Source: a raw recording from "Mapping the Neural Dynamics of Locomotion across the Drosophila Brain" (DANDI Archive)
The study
The authors image the whole brain of head-fixed adult female Drosophila by volumetric two-photon microscopy for 30 min while each fly walks or rests on a tracked ball, and ask where activity relates to starting to walk, forward speed and turning.

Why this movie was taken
It is one of many such recordings, an unselected fly aged 3-4 days; the excerpt comes from the four stretches with most variable ball movement. All neurons express GCaMP6f (nSyb-Gal4; brighter is more calcium). No stimulus is given. Dorsal is up, optic lobes at the sides. Top left: raw fluorescence averaged through depth, not motion corrected, 2.01 µm per pixel. Others: motion-corrected, high-pass filtered, z-scored, atlas-aligned activity in anterior (top right), middle (bottom left) and posterior (bottom right) slabs, smoothed in space and over 3 frames. Contrast is fixed; mottling is photon noise; single neurons are not resolved. 152 frames, 1.9 volumes per second, 0-80.33 s. Ball record (2 s means): brief small movements, mainly turning, before 42 s; sustained turning and walking about 42-62 s, forward speed highest at 56-58 s (3.3 mm/s); near rest afterwards.

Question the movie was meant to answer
Does brain activity change with the fly's walking and turning, and if so, where and when?

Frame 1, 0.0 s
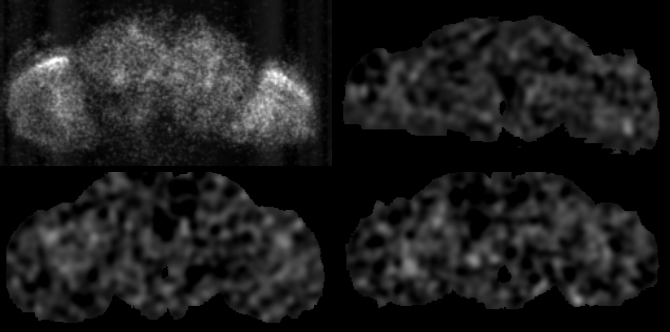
This fly's brain is a sheet of synaptic neuropils wrapped around the oesophagus, whose foramen leaves the small neuron-free gap at the midline. The optic lobes at the sides process vision; the central brain between them holds the mushroom bodies, central complex, lateral and ventral premotor regions and, lowest, the gnathal ganglia. The central brain selects and steers walking, and descending neurons carry its commands to leg circuits in the ventral nerve cord, outside this view. Ascending neurons report leg movement back. When neurons fire, calcium enters through voltage-gated channels and GCaMP6f brightens within a fraction of a second, then dims over roughly a second, so each region's signal is a slightly delayed, pooled readout of many cells. With no stimulus given, the test is whether self-generated walking and turning engage the whole brain or only particular regions.

At present the brain appears to be near baseline. Activity is low and patchy in all three slabs, with no neuropil clearly outlined and no consistent left-right difference; the faint lateral patches in the middle slab are within what noise could produce. The brighter optic lobe margins in raw fluorescence probably reflect indicator amount and optical access rather than stronger firing. The ball record shows only brief, small movements in this period.

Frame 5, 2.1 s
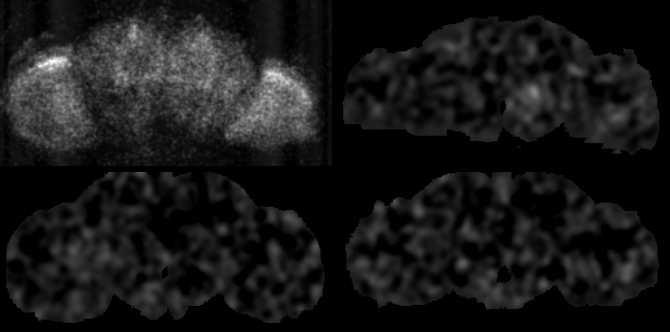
A small group of neurons beside the oesophageal foramen probably becomes more active on one side, while the rest of the brain stays near baseline. In the anterior slab, a patch there is faint for the first second and a half and stands out by 2.1 s, with no equal partner across the midline. Its position suits the antennal lobe, the first olfactory centre, although neighbouring anterior ventral neuropil could contribute.

No odour is delivered, but the fly is turning, at 24 degrees/s on average over the first 2 s with no net forward walking. Turn-related input or antennal mechanosensory input could therefore drive the patch, as could spontaneous firing. Most olfactory receptor neurons project to both lobes, so a one-sided rise would fit local or central input better than a shared odour. The signal is weak, and smoothing over three frames prolongs any fluctuation, so noise is not excluded.

The middle and posterior slabs fade slightly without outlining any region. The faint lateral patches noted at the start have not strengthened, and nothing yet resembles a broad, walking-related rise.

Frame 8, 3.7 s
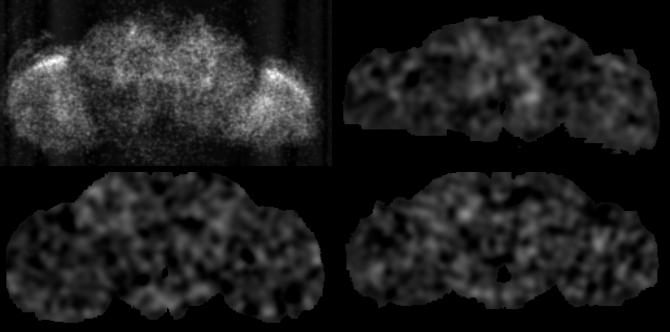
Activity begins to spread beyond the single antennal-lobe-like patch, weakly, into the ventral brain and across the midline. In the middle slab the gnathal ganglia below the foramen brighten from 2.7 s and stay raised to 3.7 s, with a fainter rise in the ventral posterior slab. These ganglia hold feeding and head-control circuits, many descending neurons and the endings of ascending neurons from the legs. The ball turns at 38 degrees/s on average between 2 and 4 s, without forward walking, so leg movement during turning is a likely reason for their engagement, although proboscis or postural movement cannot be told apart from it.

In the anterior slab the original patch persists, but its strongest part now curves dorsally, and a weaker partner appears across the midline by 3.2 s. This weakens my earlier one-sided reading and suggests partly bilateral recruitment around the dorsal antennal lobes or neighbouring neuropil. Dorsal and posterior regions lift slightly too, yet remain mottled, so a turn of this size brings well short of a clear brain-wide rise.

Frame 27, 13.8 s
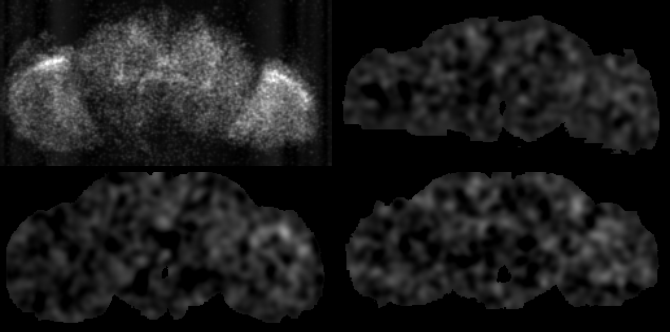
The antennal-lobe-like activity peaks on one side at about 5.3 s, largely subsides by 8.5 s, and returns weakly at about 10.1-10.6 s. Its partner across the midline does not persist, so my earlier bilateral reading now looks too strong; the ventral rise also fades.

On the same side, the dorsal posterior brain is raised from about 6.4 s, clearer at 7.4-8.0 s, and strongest and more lateral at about 10 s, while the optic lobe brightens in the middle slab and peaks near 10.6 s. Both weaken by 12.2-12.8 s, with only a faint optic-lobe patch at 13.8 s. The dorsal position could include the mushroom body calyx and lateral horn, which antennal lobe projection neurons supply on the same side, but their activity outlasting the lobe's argues against simple relay.

The ball record offers a better common cause. Turning slows to 10 degrees/s at 4-8 s, picks up to 22-24 degrees/s at 8-12 s, when the second, lopsided rise occurs, and stops after 12 s, when it fades. A turn-related signal biased to one hemisphere would fit, though one weak episode cannot show which comes first. The brain shifts within the imaging plane by only about 1 µm here, too little to explain the pattern, but movement in depth is not measured.

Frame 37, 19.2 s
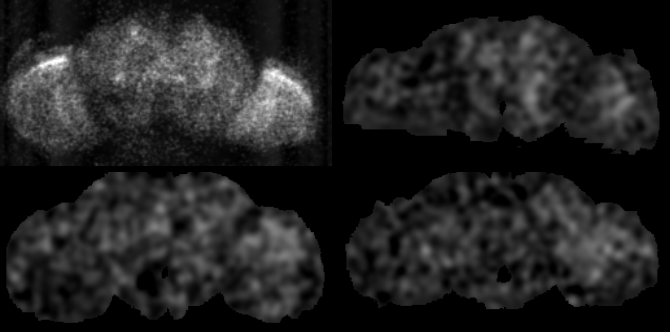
The brain stays near baseline until about 18.1 s, while the ball is almost still (1 degree/s from 12 to 18 s), then activity rises within roughly a second as the fly starts to turn. By 19.2 s, the antennal-lobe-like region beside the foramen has brightened again, together with the optic lobe in all three slabs and the lateral posterior brain on that side. The rest of the central brain lifts less, and the opposite optic lobe much less.

This is the hemisphere that was active earlier, but olfactory and visual regions now rise together, with no resolvable sequence given the three-frame smoothing. That further weakens a relay from antennal lobe to higher olfactory centres and fits a shared input better. The ball turns at 34 degrees/s on average between 18 and 20 s, with slight forward movement, so a turn-related motor, ascending or neuromodulatory signal that also reaches visual neurons is the simplest reading. In other flies, neurons linking the optic lobe with tissue around the oesophagus do follow walking (PMC10168698). The 2 s averages cannot tell whether the activity leads or follows the turn.

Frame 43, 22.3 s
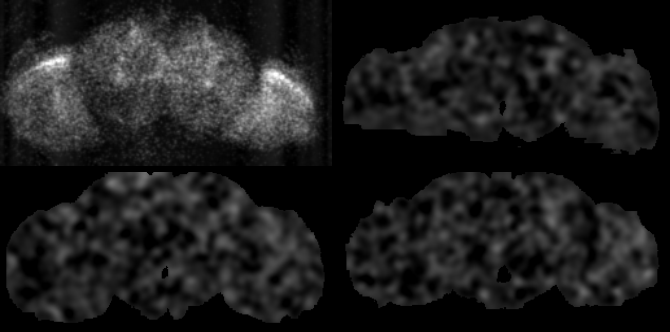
The one-sided activity proves to be a brief burst tied to a brief turn: it peaks at about 19.7-20.2 s and is greatly reduced by 21.8 s. At its height the optic lobe is active through all three slabs, together with a separate dorsolateral patch in the posterior brain, perhaps around the calyx or lateral horn, and the antennal-lobe-like region with its dorsal extension, which may include the mushroom body's vertical lobe. Weaker partners across the midline at 19.7 s, in the anterior optic lobe and dorsal posterior brain, suggest a biased bilateral event rather than a strictly one-sided one.

The anterior signal fades first, from 20.7 s, while the posterior patch and the optic lobe in the middle slab linger, as the dorsal posterior signal did earlier. Turning falls from 34 degrees/s at 18-20 s to 10 at 20-22 s and 1 afterwards, so firing probably dropped as the turn ended, with GCaMP6f decay and smoothing stretching the tail. The synchrony favours a shared turn-related drive over an olfactory relay. The brain shifts within the plane by only about 1 µm during the burst, so displacement is an unlikely cause. By 22.3 s most of the brain is back near baseline, with the dorsal optic lobe last to settle.

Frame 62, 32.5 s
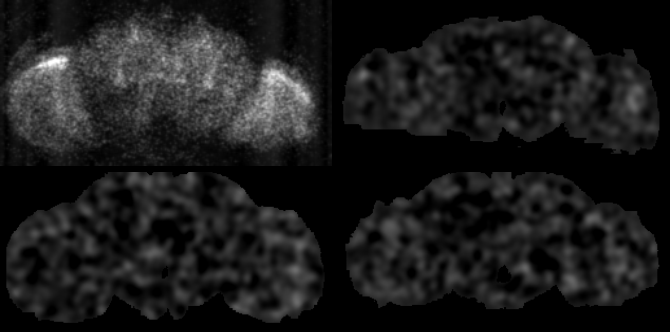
The brain stays close to baseline for most of these ten seconds, with no repeat of the one-sided burst near 20 s. The exception is a modest, broad lift at about 28.7-30.3 s: both optic lobes, the lateral posterior brain, the antennal-lobe-like region and the gnathal ganglia all brighten, one side slightly earlier than the other, and a compact spot of ventral neuropil beside the midline stands out within it. Most of this settles by 30.9 s, while the ventral spot fades more slowly.

The lift is well above the fluctuation of the quiet seconds around it, and it falls in the only stretch here when the ball moves appreciably: turning averages 14 degrees/s at 28-30 s, against 1-2 at 22-28 s and 1-4 at 30-34 s. A small turn, with leg movement reported by ascending neurons or a neuromodulatory signal, could therefore drive it, and it involves fewer regions strongly than the faster turn near 19 s did.

A small dorsal posterior patch at 25.5 s and a faint optic lobe patch in the anterior slab at 32.5 s are too weak and isolated to count as responses. The near-still seconds before and after the lift give a useful resting reference.

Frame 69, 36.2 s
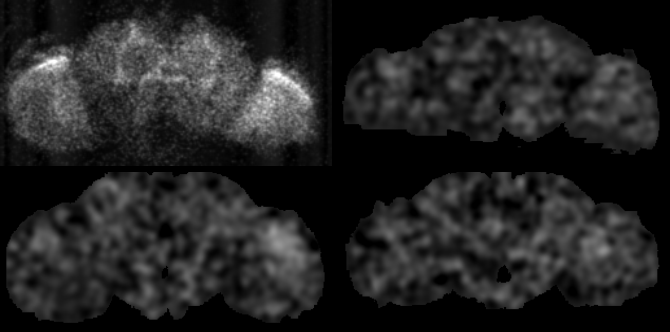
The brain leaves its quiet baseline as a new, broad but lopsided rise begins with another small turn. Activity stays low to 35.1 s, lifts at 35.6 s, then climbs steeply by 36.2 s. One optic lobe leads, most clearly its dorsal part in the middle slab. The antennal-lobe-like region beside the foramen on the same side brightens with it, as does the anterior optic lobe.

By 36.2 s the opposite optic lobe has a weaker partner, and the anterior central brain and lateral posterior brain also lift. This again looks like a biased bilateral event with shared drive reaching visual and ventral neuropils together. The ball record supports a turn as the source: turning is 7 degrees/s at 34-36 s and 17 at 36-38 s, after about 1 at 32-34 s. The leading lobe is the one that led near 19 s, but the record gives speed without direction, so whether the two turns went the same way is unknown. The brain shifts in the plane by well under 1 µm, so displacement probably contributes little.

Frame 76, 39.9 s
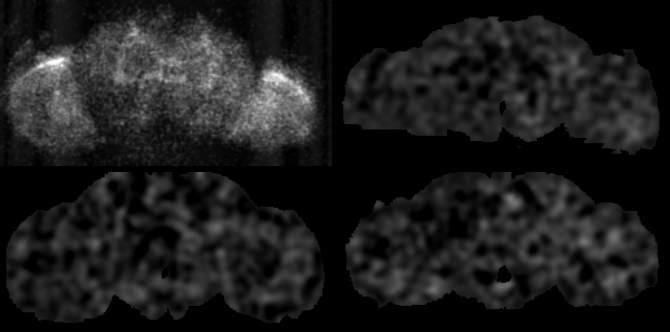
The broad rise proves to be another brief, biased bilateral burst, matching a brief turn. It peaks at about 36.7 s, when the dorsal optic lobe on the leading side is strongest in the middle slab, the opposite lobe has a clear but weaker partner, and the lateral posterior brain is raised on both sides. The optic lobes begin to even out by 37.2 s as the leading lobe fades, and by 38.3 s most of the brain is close to baseline. The ball turns at 17 degrees/s at 36-38 s and at 3 afterwards, so the fall fits firing that ended with the turn, followed by GCaMP6f decay.

The antennal-lobe-like region behaves partly independently, with a second, compact peak at about 38.3 s after the optic lobes have settled, and the dorsal posterior brain on the same side also stays raised to about 39.4 s. One drive therefore does not explain all the activity, and some of it outlasts the turn. By 39.9 s the antennal-lobe-like patch has gone, leaving at most a curved outline, and a dark arch above the foramen in the middle slab is no more than the usual mottling. No brain-wide preparatory rise is visible by 39.9 s.

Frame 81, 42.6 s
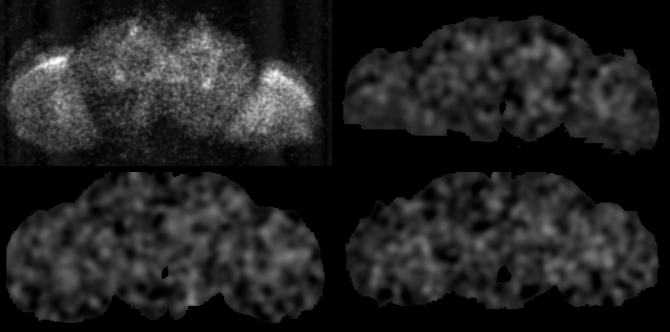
The brain now begins a widespread rise as sustained turning starts. Activity stays low until about 41.5 s, lifts slightly at 42.0 s, and by 42.6 s has increased in all three slabs: both optic lobes, the dorsal and anterior central brain, and the lateral posterior brain. Unlike the earlier bursts, no single optic lobe clearly leads, which fits a shared motor, ascending or neuromodulatory drive better than a local sensory input. Turning averages 3 degrees/s at 40-42 s and 52 at 42-44 s, so the rise coincides with movement onset to within the 2 s averages; whether it precedes the first step or follows it cannot be told. In other flies most regions become active at or after walking begins, and only a few before it (PMC10168698).

Before this, a compact patch dorsal to the foramen in the middle slab appears faintly at 39.9-40.4 s, stands out at 41.0 s, and by 42.6 s is hard to separate from the general lift. It could include part of the central complex, which helps steer walking, but it is barely brighter than its surroundings. The brain's position in the plane is steady across the onset, so displacement is an unlikely cause of the broader rise.

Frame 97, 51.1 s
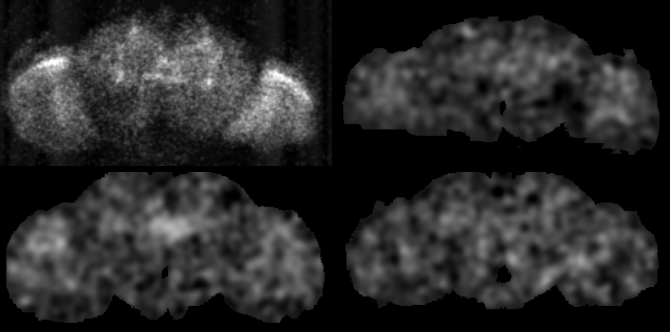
Brain activity comes in waves that follow the fly's turning. The rise that began at 42.0-42.6 s strengthens by 44.2 s, spanning the anterior central brain, including tissue beside the foramen, and the optic lobes, while the ball turns at 52-61 degrees/s. It eases after 46.8 s and falls to about a quarter of its height by 48.9-49.5 s, just as turning drops to 13 degrees/s at 48-50 s. By 51.1 s, with turning back at 56 degrees/s, both optic lobes and the dorsal anterior brain rise again, while the anterior ventral brain stays lower, so this wave has a different pattern. Bout-by-bout motor, ascending or neuromodulatory drive explains this well.

A midline patch dorsal to the foramen in the middle slab joins in and then stands apart. It emerges from its surroundings by about 43.6-44.2 s, is clear at 46.8-47.3 s, loses over half its strength in the pause but does not vanish, and is broad and stronger again at 51.1 s. Its position suits the central complex, perhaps the fan-shaped body, whose neurons in other work encode heading and steering. The same place brightens in raw fluorescence while the brain moves in the plane by well under 1 µm, which makes displacement an unlikely source.

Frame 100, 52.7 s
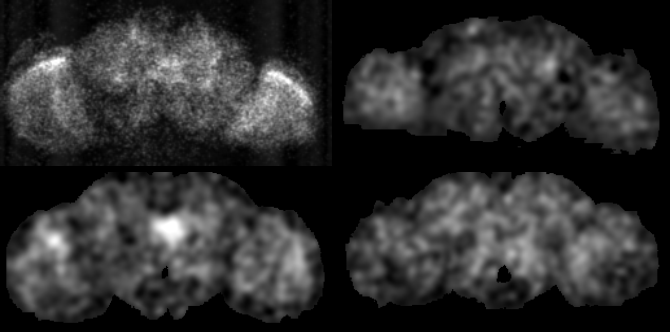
A compact group of midline neuropil, probably in the central complex, becomes the most active region seen so far while the fly turns at 56-61 degrees/s and walks forward at 1.0-1.6 mm/s. The patch dorsal to the foramen in the middle slab strengthens in every volume from 51.1 to 52.7 s, contracting from a wide band to a dense spot whose core reaches the top of the display range. The fan-shaped or ellipsoid body would fit, and steering-related input could drive it, but a heading signal cannot be read at this resolution. Raw fluorescence brightens at the same place more than in neighbouring tissue, and the brain hardly shifts in the plane, so a real local calcium rise is the better explanation than displacement.

The wider wave is now reaching the posterior brain, which brightens on both sides by 52.7 s. The optic lobes also rise in the middle slab, with a focal dorsal patch on one side and a broader lateral rise on the other. The gnathal ganglia stay low, so this is regional recruitment rather than uniform brain-wide activation.

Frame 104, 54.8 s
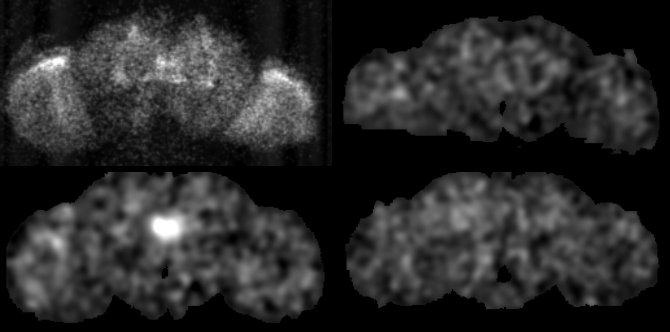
The midline neuropil, probably in the central complex, stays strongly active while parts of the wider wave ebb, so this signal is beginning to separate from the rest of the brain. The patch grows denser through 53.7-54.3 s and remains intense at 54.8 s. Over the same second the optic lobe on one side loses about half its activity and the lateral posterior brain declines, whereas the other optic lobe, especially its dorsal part, and the dorsal posterior brain of that hemisphere stay well above rest. The fly is still turning at 54-61 degrees/s, though forward speed has eased to 0.7 mm/s, which may be why the wave weakens without collapsing.

A midline signal lasting several seconds needs continued firing, not just slow GCaMP6f decay. Sustained steering drive, input accumulated over the bout or a change in internal state could supply it.

A streak runs laterally from the patch to one side at 53.7 s and is almost gone by 54.8 s. It could be neurites linking the ellipsoid body to the bulb, but it is weak and brief. Raw fluorescence at the patch is now nearly a fifth above its resting level, with only a few per cent of change in the tissue beside it and hardly any shift in the plane, which argues against displacement as its source; a depth shift confined to one spot would be needed.

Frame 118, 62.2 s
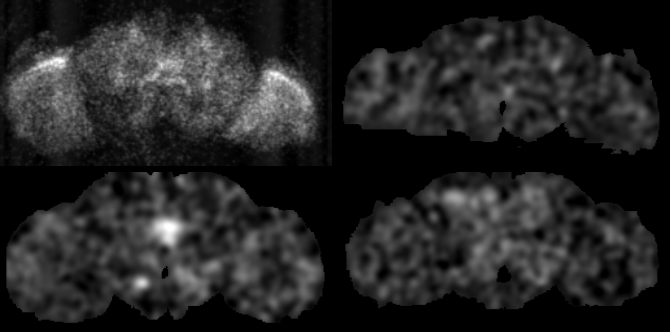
The dorsal brain joins in strongly as the fly walks fastest, then quietens as the walking bout ends. The dorsal posterior brain, still raised from the previous wave, climbs again from about 56 s, is active in both hemispheres by 56.9 s and peaks at about 59.6-60.1 s, stronger on one side throughout. The dorsal anterior brain lifts over the same seconds, and the optic lobe of the stronger side is well above its partner. All largely fade by 62.2 s. Forward speed peaks at 56-58 s (3.3 mm/s) and turning drops to 20 degrees/s at 58-60 s, so the dorsal rise outlasts the fastest walking by about two seconds. GCaMP6f decay explains part of this, but a peak after the speed maximum suggests feedback or slower modulatory drive rather than a simple command.

The midline neuropil, probably central complex, stays intense through about 59.6 s, then shrinks and dims, though it is still clear at 62.2 s. Having risen several seconds before peak speed, it is unlikely to report forward speed alone.

A compact ventral patch beside the foramen emerges at 57.5-58.0 s and is strongest near 61 s, with a weaker partner across the midline from about 59 s. In the posterior slab a second patch, just dorsal to the foramen and off the midline, peaks at 61.2 s. Both suggest that premotor or mechanosensory neuropil around the oesophagus is engaged as walking slows.

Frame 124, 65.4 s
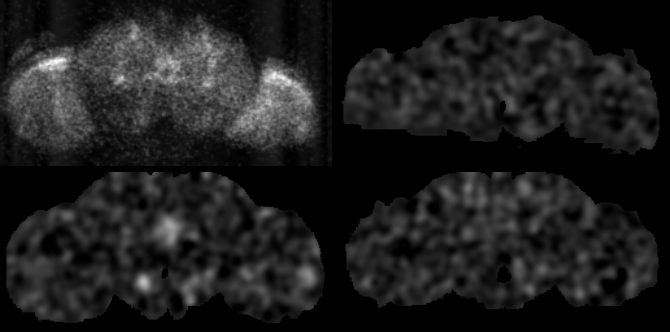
The midline neuropil, probably central complex, stays active for about two seconds after the fly comes near rest, then switches off while the rest of the brain settles. Having dimmed from about 60 s, its patch holds a plateau at roughly two-thirds of its peak from 62.2 to 64.4 s, stretching ventrally toward the foramen, then loses about two-fifths of its strength in a single second, by 65.4 s. GCaMP6f can clearly fall that fast here, so the plateau before it is not slow decay: firing probably continued after walking, perhaps reflecting a lasting heading, accumulated-turn or internal-state signal. Raw fluorescence agrees, because the midline is still bright at 63-64 s when the tissue beside it has returned to its resting level, which makes a general tissue shift an unlikely explanation.

The dorsal posterior brain is still slightly raised at 62.8 s, with compact dorsal spots, mainly on the side that led before. It fades over the next seconds and is near baseline by 65.4 s. The small ventral patch beside the foramen dips at 63.8-64.4 s, then recovers at 64.9-65.4 s as the midline fades, so the two are not following one common drive.

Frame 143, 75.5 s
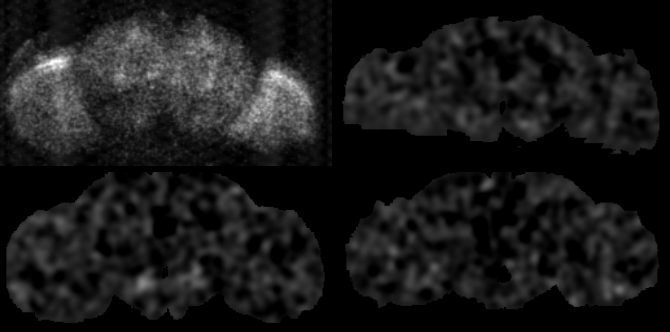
The brain settles into rest, and the midline neuropil, probably central complex, finishes switching off: its patch is dim at 67.0 s and indistinguishable from background by 68.1-68.6 s, about six seconds after near rest began. This slow end fits firing that wound down over seconds, as a lingering steering or internal-state signal might, with GCaMP6f decay extending it. The same spot is mostly dark from then to 75.5 s, which could be reduced firing, but high-pass filtering can also leave an undershoot after sustained activity. In raw fluorescence the midline returns to about its resting brightness by 68-70 s, as expected if the patch was a calcium signal that ended.

The ventral neuropil beside the foramen fades by 68.6 s, then returns weakly at about 70 s and again at 75.5 s, with faint signal across the midline. It may carry small postural or proboscis-related activity, but this is near noise. Elsewhere no broad wave occurs while the ball turns at only 1-3 degrees/s, consistent with the earlier waves depending on movement.

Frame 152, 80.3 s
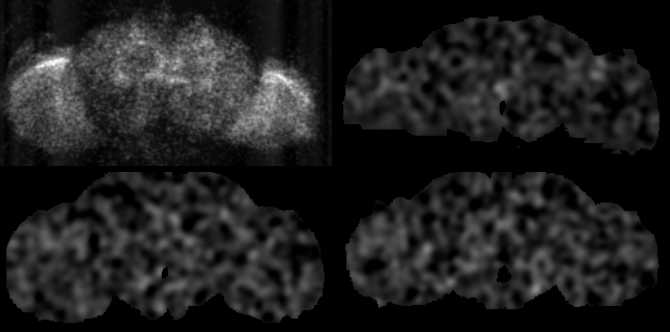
The brain stays at rest while one small group of neurons, in ventral neuropil beside the foramen, remains active. Its patch in the middle slab persists from 75.5 s, is compact and strongest at 78.7-79.3 s, with a much weaker partner across the midline, and is fading by 80.3 s, so my "near noise" reading was too cautious. It lies where a ventral patch appeared late in the walking bout, but the ball is now almost still (1-3 degrees/s), so it does not need walking. Premotor or mechanosensory activity linked to posture or the proboscis is possible.

The midline neuropil, probably central complex, does not clearly reactivate. Its dark spot fills in by about 78.7-79.3 s, as either recovering firing or a fading filter undershoot would predict, and it lifts only slightly in the last second. The finer late mottling is not clearly neural.

Across this excerpt, activity changes with movement. Broad waves accompany sustained turning and peak walking, weaken when turning pauses at 48-50 s, and are absent at rest. The brief lopsided rises near 10, 20, 29 and 36 s also fall where the ball turned, while the turning in the first 4 s drew only a weak, local response. A midline signal outlasts the bout. One bout and 2 s averages cannot establish lead or cause.

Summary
In this fly, central brain circuits select and steer walking, descending neurons send commands to the leg circuits, and ascending neurons report movement back. GCaMP6f pools these neurons' calcium with about a second of lag. Before 42 s, the brain was mostly near baseline, broken by brief rises near 10, 20, 29 and 36 s. Those near 20 and 36 s were the clearest, joining one optic lobe, the antennal-lobe-like region on that side and the lateral posterior brain. Each fell where the ball record shows a short turn (14-34 degrees/s against about 1 at rest).

As sustained turning began, a more symmetrical rise spread through all slabs (from 42.0-42.6 s), sank when turning paused at 48-50 s and returned at 51-54 s. Dorsal anterior and posterior brain rose again around and after peak walking (56-60 s). Midline neuropil, probably central complex, emerged by about 44 s, was intense from about 52 to 60 s, and held a plateau to 64.4 s, two seconds after walking stopped. It was gone by 68.6 s. At rest, only a small ventral patch stood out, at about 75-79 s.

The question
Yes: brain activity changes with movement, broadly but unevenly. Over the whole excerpt, brain-wide activity follows turning speed (correlation 0.78 across 2 s bins), and it does so about equally in four other flies (about 0.7-0.8). In all five flies the true alignment beats every shifted one. The rise at 42 s, the lull at 48-50 s, the return at 51 s and the quiet after 62 s all match the ball. The optic lobes, anterior brain beside the foramen, and dorsal and lateral posterior brain take part; the gnathal ganglia do so weakly.

The clearest local change is in the midline neuropil, intense at 54.8 s but absent at 0, 19.2 and 39.9 s and weak at most at 80.3 s. It builds before the fastest walking and outlasts it, so it does not simply follow forward speed. The match is looser before 42 s: turning of 24-38 degrees/s in the first 4 s brought little beyond a local anterior and ventral response. One long bout and 2 s averages leave lead, lag and cause unresolved.

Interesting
1. The midline neuropil seems to accumulate the bout. Its time course matches turning summed with a memory of about 8 s (correlation 0.97) far better than turning itself (0.61), whereas the same place in four other flies follows turning directly without a long tail. With one long bout, summed forward walking fits nearly as well. The signal is probably neuronal: raw fluorescence there rises by about a fifth over a spot some 55 µm wide, tissue beside it changes far less, and the brain shifts by under 3 µm in the plane. Confidence is high that it is local, moderate to high that it is neuronal, and low for cell type. Imaging ellipsoid-body or fan-shaped-body lines over many bouts of different lengths, with a calcium-insensitive second fluorophore, would test accumulation against arousal.

2. Optic lobe activity is lopsided without a given stimulus, and the favoured lobe differs between the turns near 20 and 36 s and the late part of the long bout (55-60 s). Turn-direction signals reaching visual neurons could explain this, but the record gives turning speed without direction. Confidence is low to moderate. Comparing the lobes with signed, frame-rate turning velocity, in darkness, would test it.

3. Ventral neuropil beside the foramen becomes active late in walking (57-67 s) and again at rest near 75-79 s, mainly on one side. It may serve posture, grooming or the proboscis. Confidence is low. Simultaneous video of legs, antennae and proboscis would test it.

